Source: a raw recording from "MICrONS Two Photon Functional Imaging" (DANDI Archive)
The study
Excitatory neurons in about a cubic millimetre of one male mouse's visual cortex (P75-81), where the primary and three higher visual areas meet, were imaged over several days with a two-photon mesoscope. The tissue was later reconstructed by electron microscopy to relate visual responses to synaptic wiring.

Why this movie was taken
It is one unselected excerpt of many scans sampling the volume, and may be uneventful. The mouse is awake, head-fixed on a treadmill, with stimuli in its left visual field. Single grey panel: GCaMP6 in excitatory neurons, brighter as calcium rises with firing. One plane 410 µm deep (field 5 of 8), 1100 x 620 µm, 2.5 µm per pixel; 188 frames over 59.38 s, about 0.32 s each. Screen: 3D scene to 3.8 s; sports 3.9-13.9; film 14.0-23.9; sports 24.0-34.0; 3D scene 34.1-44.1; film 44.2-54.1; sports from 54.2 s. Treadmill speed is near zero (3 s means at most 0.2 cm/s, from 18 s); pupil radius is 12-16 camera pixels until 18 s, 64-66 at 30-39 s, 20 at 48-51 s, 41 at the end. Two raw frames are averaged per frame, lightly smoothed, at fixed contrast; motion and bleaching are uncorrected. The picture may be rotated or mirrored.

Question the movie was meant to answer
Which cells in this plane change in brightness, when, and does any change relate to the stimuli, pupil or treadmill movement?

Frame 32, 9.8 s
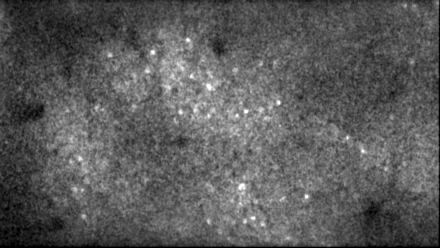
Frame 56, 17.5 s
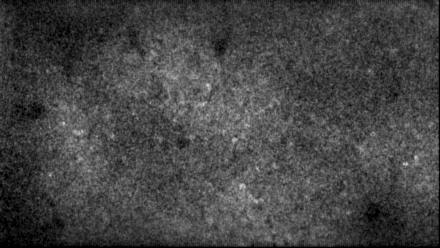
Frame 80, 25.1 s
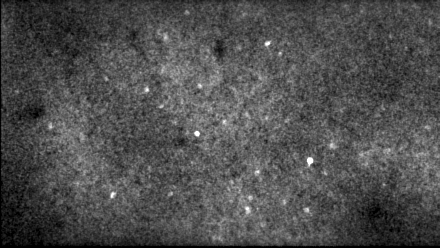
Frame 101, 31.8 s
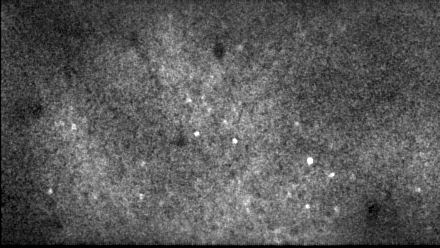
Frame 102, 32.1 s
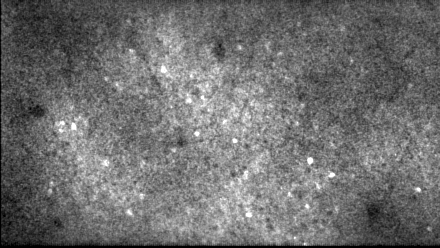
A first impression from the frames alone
Two neighbouring neurons take opposite turns as pupil size changes. Seen: the right member of the pair is visible in nearly every sampled frame from 8.3 to 17.5 s and again from 45.7 to 59.4 s. It is not evident in the sampled frames from 25 to 35 s. In that interval a separate neuron about 20 µm to its left is visible instead (25.1, 25.4, 27.0, 33.7, 34.6 s). The first interval has a small pupil and the left cell's interval a wide one; the right cell returns as the pupil narrows and stays through the later partial dilation. The notes treat these as turnover within the upper-middle group. Established: neuromodulators linked to pupil size can excite some cortical neurons and suppress neighbours, partly through different interneurons. Inference: the two cells may have opposite state preferences despite sharing local input. A reversible focal shift that exchanges two cells at different depths could look the same. Sideways motion of about 1 µm cannot explain a 20 µm exchange.

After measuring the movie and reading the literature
Two neighbouring neurons active at different times
Two neurons 20 µm apart in mouse visual cortex took turns being bright during one minute with one large pupil dilation, but one of them was dim at one moment and bright at another with the same pupil size, so a link to the animal's state is not established.

What cannot be tested comes first: one minute with one large dilation and no repeated clip cannot establish a state preference or separate it from what was on the screen.

What is seen: in one pair of cells 20 µm apart, the right one (R) is bright before 18 s and again from 45 s, and the left one (L) mainly between, when the pupil is wide. The signals reach about 2000 raw units against frame noise of 166, and shifts stay within 2.1 µm. L is not steadily on: it has two transients, at 24 and 32 s, nearly lapses between them at pupil 62, and fires weakly at 48-50 s at pupil 20 while R is bright. R is two sources about 10 µm apart, and the one that returns is the upper.

Is it pupil-linked? The evidence is split. The opposition (r = -0.73 and +0.68) is the strongest of 357 near pairs, and none of 165 time-shifted pupils gave a pair as strong, so choosing the pair does not explain it, though the shifts are not independent. L stays low whenever pupil is below 42 in the matched bins, as a gated cell would. But R fails: in 3 of 3 matched bins it is low in the first dilation and about three times higher in the second. It stays low after the pupil narrows, then jumps in one frame at 45.4 s, about a second after a film clip began. Most other pupil-negative cells do not do this (2 of 17 clearly higher in the second dilation). I therefore favour separate, sparse activity by two neurons, perhaps partly driven by the picture, at only about even odds, with opposite state preference next.

Focus needs care. The pattern of inactive pixels, vessels included, follows pupil (r = 0.92) and partly reverses, and non-rigid registration does not remove this. It could be axial movement, vessel calibre or neuropil, and may explain the lower R source fading. It does not explain the whole exchange: R is dim and bright at similar index values. L-on and L-off windows match each other at 0.89-0.93, slightly below the 0.99 of two off windows, so a contribution is not excluded.

Beyond this pair, opposed neighbours are 2.0% of near pairs against about 1% of farther ones, and exceed the shift control in 1 of 3 other varying-pupil movies.

The passages of the source paper I read do not report this. The nearest result, PMC9279161, already describes excitatory V1 cells preferring large-pupil or small-pupil periods. What would be left as new is one adjacent pair and R's unexplained history dependence. The full scan is the test.

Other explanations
1. Opposite preference for pupil-linked state (about 33%). For: r -0.73/+0.68, selection-corrected shift test, L's matched behaviour. Near opposed pairs are 7 of 357 (2.0%) against 0.9-1.2% of farther pairs. Cross-correlation with pupil is broad, peaking at +0.6 to +1.9 s for R and -1.9 to -1.3 s for L, so lag does not decide. Against: R's mismatch in 3 of 3 bins, L's event at pupil 20, one cycle, only 1 of 3 other varying-pupil movies.
2. Reversible focal shift exchanging cells at different depths (about 12% as main cause; likely a modest contributor). For: the pattern of inactive pixels tracks pupil (projection r 0.92, vessel-dark pixels 0.89), and windows grow less alike with pupil difference, not removed by non-rigid registration (-0.69; partial -0.74). Given pupil, R still relates to this index (-0.28), more than to pupil given the index (-0.17); for vessel-dark pixels the order reverses (-0.19, -0.31). Two L-off windows match each other at 0.99 and two L-on windows at 0.92, while on-off matches are 0.89-0.93: slightly for this rival or for scattered activity. It may explain loss of the lower R source. Against: at similar index (about 0.08-0.17) R is dim at 20-24 and 41-45 s and bright at 45-48 and 54-57 s; one-frame onsets. The index is not a calibrated depth; vessel calibre or neuropil could also move it.
3. Sideways motion, bleaching or neuropil leakage (under 5%): shifts at most 2.1 µm, R recovers, L-neuropil r 0.07; but R-neuropil r is 0.41.

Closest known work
PMC9279161 (passages opened): nearest. Mouse V1 two-photon; some excitatory cells are more active when the mouse is aroused with a large pupil, others when inactive with a small pupil. Same: both signs among excitatory cells. Differs: grey screen, running included, populations; pairs 20 µm apart not addressed in the passages read. Left as new here: at most one adjacent pair, with an unexplained history dependence in R.
PMC9481246 (passages opened): V1 units during natural movies, most positively and a smaller group negatively modulated by pupil. Differs: Neuropixels, repeated movies, no neighbour pairs.
PMC11981942 (passages opened): model of mouse visual cortex applied to MICrONS, with pupil and locomotion as inputs; removing the modulation module lowers accuracy by 2.8%. No opposed neighbours in the passages read.
PMC7318612 (passages opened): axial shifts of several µm in behaving mouse V1 change brightness; somata said to be affected relatively little. Bears on rival 2.
PMC8853659 (passages opened): human MEG, not a match.
PMC5883328, PMC5105162 (abstracts only): area-level or axonal arousal signals.

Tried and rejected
Pupil size alone as driver of R: rejected in 3 of 3 matched bins; not rejected for L. Chance from picking the pair: not supported by the shift test (0 of 165, shifts not independent), which goes against my leading account. Focal shift as sole cause: disfavoured, not excluded. Lateral motion: rejected. Enrichment of opposed neighbours: about twofold on 7 pairs, 1 of 3 other varying-pupil movies. L's on-off pattern is shared by 19 of 46 pupil-positive ROIs, and 22 of 46 rise at 32 s, so L is one of a group.
Could it be made by processing? Two-frame averaging and 0.6 px smoothing cannot move a spot 8 px. A single plane cannot tell depth change from activity. The one-minute excerpt can by itself create or exaggerate pupil correlations. Fixed contrast was inverted before measuring; pixels at 255 stay clipped. Pupil is known only as 3 s means, interpolated.
Structural index: no z-stack calibration. The steady-pupil movie shows no pupil relation (partial 0.02-0.04), nor does rec_15988237 (-0.05 to -0.07); rec_15988233 and rec_15988222 show a weaker one (-0.47, -0.61).

